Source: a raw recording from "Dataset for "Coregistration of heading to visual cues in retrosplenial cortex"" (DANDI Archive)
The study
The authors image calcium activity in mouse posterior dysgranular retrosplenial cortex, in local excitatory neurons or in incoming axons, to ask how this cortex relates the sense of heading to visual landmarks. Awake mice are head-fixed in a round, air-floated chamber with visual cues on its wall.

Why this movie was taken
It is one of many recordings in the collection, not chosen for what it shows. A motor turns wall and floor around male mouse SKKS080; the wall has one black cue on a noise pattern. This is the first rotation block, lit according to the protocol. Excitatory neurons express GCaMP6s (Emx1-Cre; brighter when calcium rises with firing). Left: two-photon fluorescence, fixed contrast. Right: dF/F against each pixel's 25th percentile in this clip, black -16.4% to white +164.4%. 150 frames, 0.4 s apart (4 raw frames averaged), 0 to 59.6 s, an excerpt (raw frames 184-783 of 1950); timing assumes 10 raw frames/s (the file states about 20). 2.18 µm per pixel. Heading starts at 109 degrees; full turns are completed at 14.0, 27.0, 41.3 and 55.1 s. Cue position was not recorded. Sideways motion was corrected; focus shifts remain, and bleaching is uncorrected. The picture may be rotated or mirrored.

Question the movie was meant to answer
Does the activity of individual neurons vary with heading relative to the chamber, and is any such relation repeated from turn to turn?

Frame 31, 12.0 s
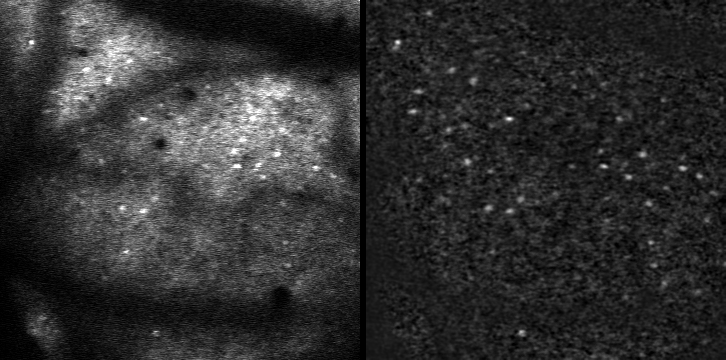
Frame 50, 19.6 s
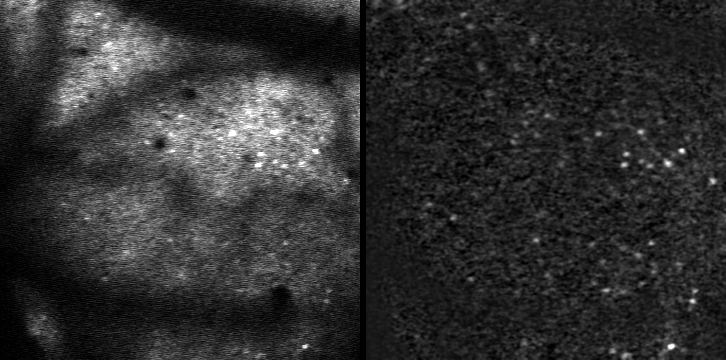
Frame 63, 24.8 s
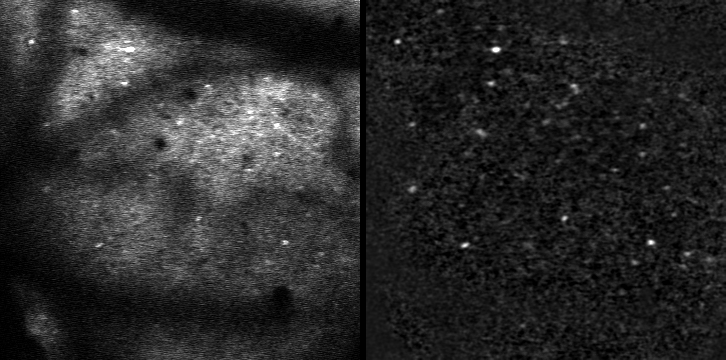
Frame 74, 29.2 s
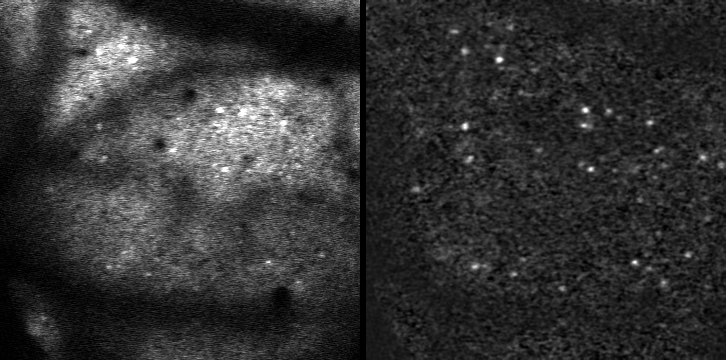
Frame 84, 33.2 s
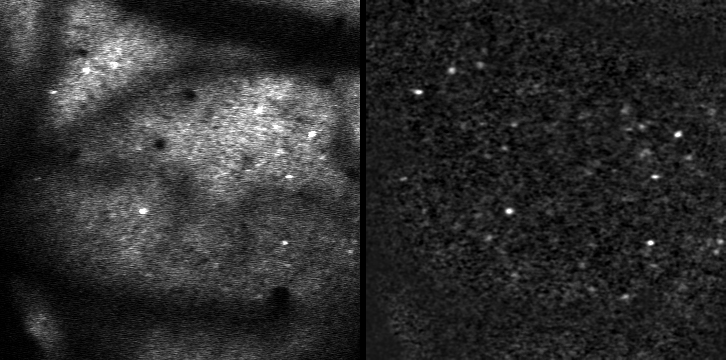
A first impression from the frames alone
One neuron fires in a narrow heading range on all four turns. Seen: the cell brightens at about 11.2, 24.8, 39.2 and 52.4 s, between about 34 and 48 degrees, and is otherwise nearly silent apart from one early rise at 36.4 s. This is the cleanest single-cell repeat in the clip. The wall and floor turned around a still head, so inference favours a visual or landmark response over a vestibular one. The intervals fit a constant period of about 14 s almost as well as they fit heading, because the turns were nearly equal in length.

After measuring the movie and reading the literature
One brain cell fires at one heading repeatedly
As a patterned chamber turned around a mouse whose head was held still, one brain cell of 138 examined lit up at nearly the same chamber angle on four of four turns, as the source paper describes for such cells, but this minute of film cannot say whether the angle, the regular timing or a slowing of the chamber near that angle drove it.

The tests that would settle the cause are missing: this 60 s excerpt has four nearly equal turns, light throughout, one cue and no paw or eye tracking. What follows separates what is seen from what drives it.

Seen: one cell of 138 brightens on four of four turns, peaking at headings 35-48 degrees, 6.8 to 9 robust noise units above its surround. It is the most reliable cell in the field (mean r 0.84) and survives correction for selection (family-wise p 0.0002-0.002), though a cruder test gave only p=0.004 uncorrected. One other cell also passes the strict cut-off. The early turn-3 rise is real and comes from the same place.

Could processing have made it? Averaging four frames blurs timing to 0.4 s (about 10 degrees) and heading was interpolated from 1.5 s samples, so the onset agreement is less exact than it looks. Neither can create a bright soma at one place four times. I measured the fluorescence panel, so the baseline used for the change panel does not matter. The surround and static structure do not follow the peaks. The excerpt matters most: it is 600 of 1950 raw frames and may not represent the rest. The frame-rate uncertainty (10 or 20 per second) rescales durations.

Cause, untested: I favour ordinary heading or landmark tuning (75%). Two results go against certainty. A constant 13.8 s period predicts held-out turns as well as heading (R2 0.50 against 0.47). The chamber also slows at 345-45 degrees on all four turns (19 against 28 degrees per second), and speed plus acceleration predicts nearly as well (0.43, null 95% 0.03). In favour of heading, the onset stays at a fixed angle while its lag from the slowest moment varies, and two milder slowings elsewhere evoke nothing. Only 6 of 12 nominally reliable cells predict held-out turns from heading, so the population gives limited help. Of five other movies, two contain a cell passing the cut-off, one of them on only two turns and failing held-out prediction.

The fixed head makes vestibular drive unlikely, but walking and floor motion are as available as vision, and the paper finds that losing them degrades heading cells. The early turn-3 rise accompanies a whole-field increase; a shift of the whole map is not supported.

The source paper already reports this phenomenon (Fig. 1G caption; 452 of 3179 neurons). Nothing in the repeated response is new. The slowing is a caution for this recording only.

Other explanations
1) Response to chamber slowing or re-acceleration, visual or through the paws (about 15%). Speed averages 19 deg/s at 345-45 deg against 28 elsewhere, slowed on 4 of 4 turns. Speed predicts this cell above its null; variable lag and 0 of 2 responses to milder slowings elsewhere speak against it. By 45-deg bin, 0-45 is clearly slow in rec_16005611 and rec_16005630, mildly in rec_16005666, not clearly in rec_16005614 or rec_16005733; mechanical, behavioural or tracker cause unknown. 2) Fixed period near 13.8 s (about 6%): not separable. Scatter 0.26 s about heading, 0.35 s about a period, 0.4-s frames; turn lengths 13.3-14.3 s. 3) Chance selection (about 1%): family-wise p 0.0002-0.002, although the resultant-length test alone would not survive correction. 4) Focus, motion, neuropil or processing artefact (about 2%): annulus and static structure do not follow the peaks. The remaining 1% or so is unspecified. For the turn-3 early rise: it occurs as whole-field brightness climbs from 63 to 72 and active ROIs from 5 to 12, so a state or movement change is the simplest reading, untested. A whole-map shift is not supported: similarly tuned cells 20 and 72 fired near their usual heading on that turn.

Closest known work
Nearest: PMC10082791 (opened, passages). Same dataset and phenomenon, with thousands of cells, darkness and paired cues. Nothing in the repeated heading response is left as new; only the slowing near 0-45 deg as a possible confound in this recording was not seen in the passages read. PMC6124005 (opened, passages): rat retrosplenial head direction cells, unipolar, about 49 deg wide; freely moving, electrodes, different width measure. PMC10932540 (opened, passages): mouse retrosplenial and thalamic head direction cells follow cue rotation and drift in darkness, 12% of retrosplenial cells tuned; freely moving. PMC7064342 (abstract only): landmark anchoring in head-fixed mice, different task. PMC8823706 (abstract only): angular head velocity in retrosplenial cortex, vestibular input dominant; relevant to the speed rival but with head motion.

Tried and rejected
Following the cell into rec_16005611 and rec_16005614: fields do not match. Coherent early shift of the heading map on turn 3: turn 2 versus 3 lag only -12 deg, other turn-3 pairs peak weakly at lags of 132-168 deg, and co-tuned cells did not join. Focus as cause: no drop at the peaks. Separating heading from time and speed by residuals or leave-one-turn-out prediction: inconclusive. Adding speed to heading did not improve prediction for this cell (R2 0.37). Resultant-length test: replaced by turn-to-turn reliability, the paper's kind of criterion, because the former was underpowered; both are reported.

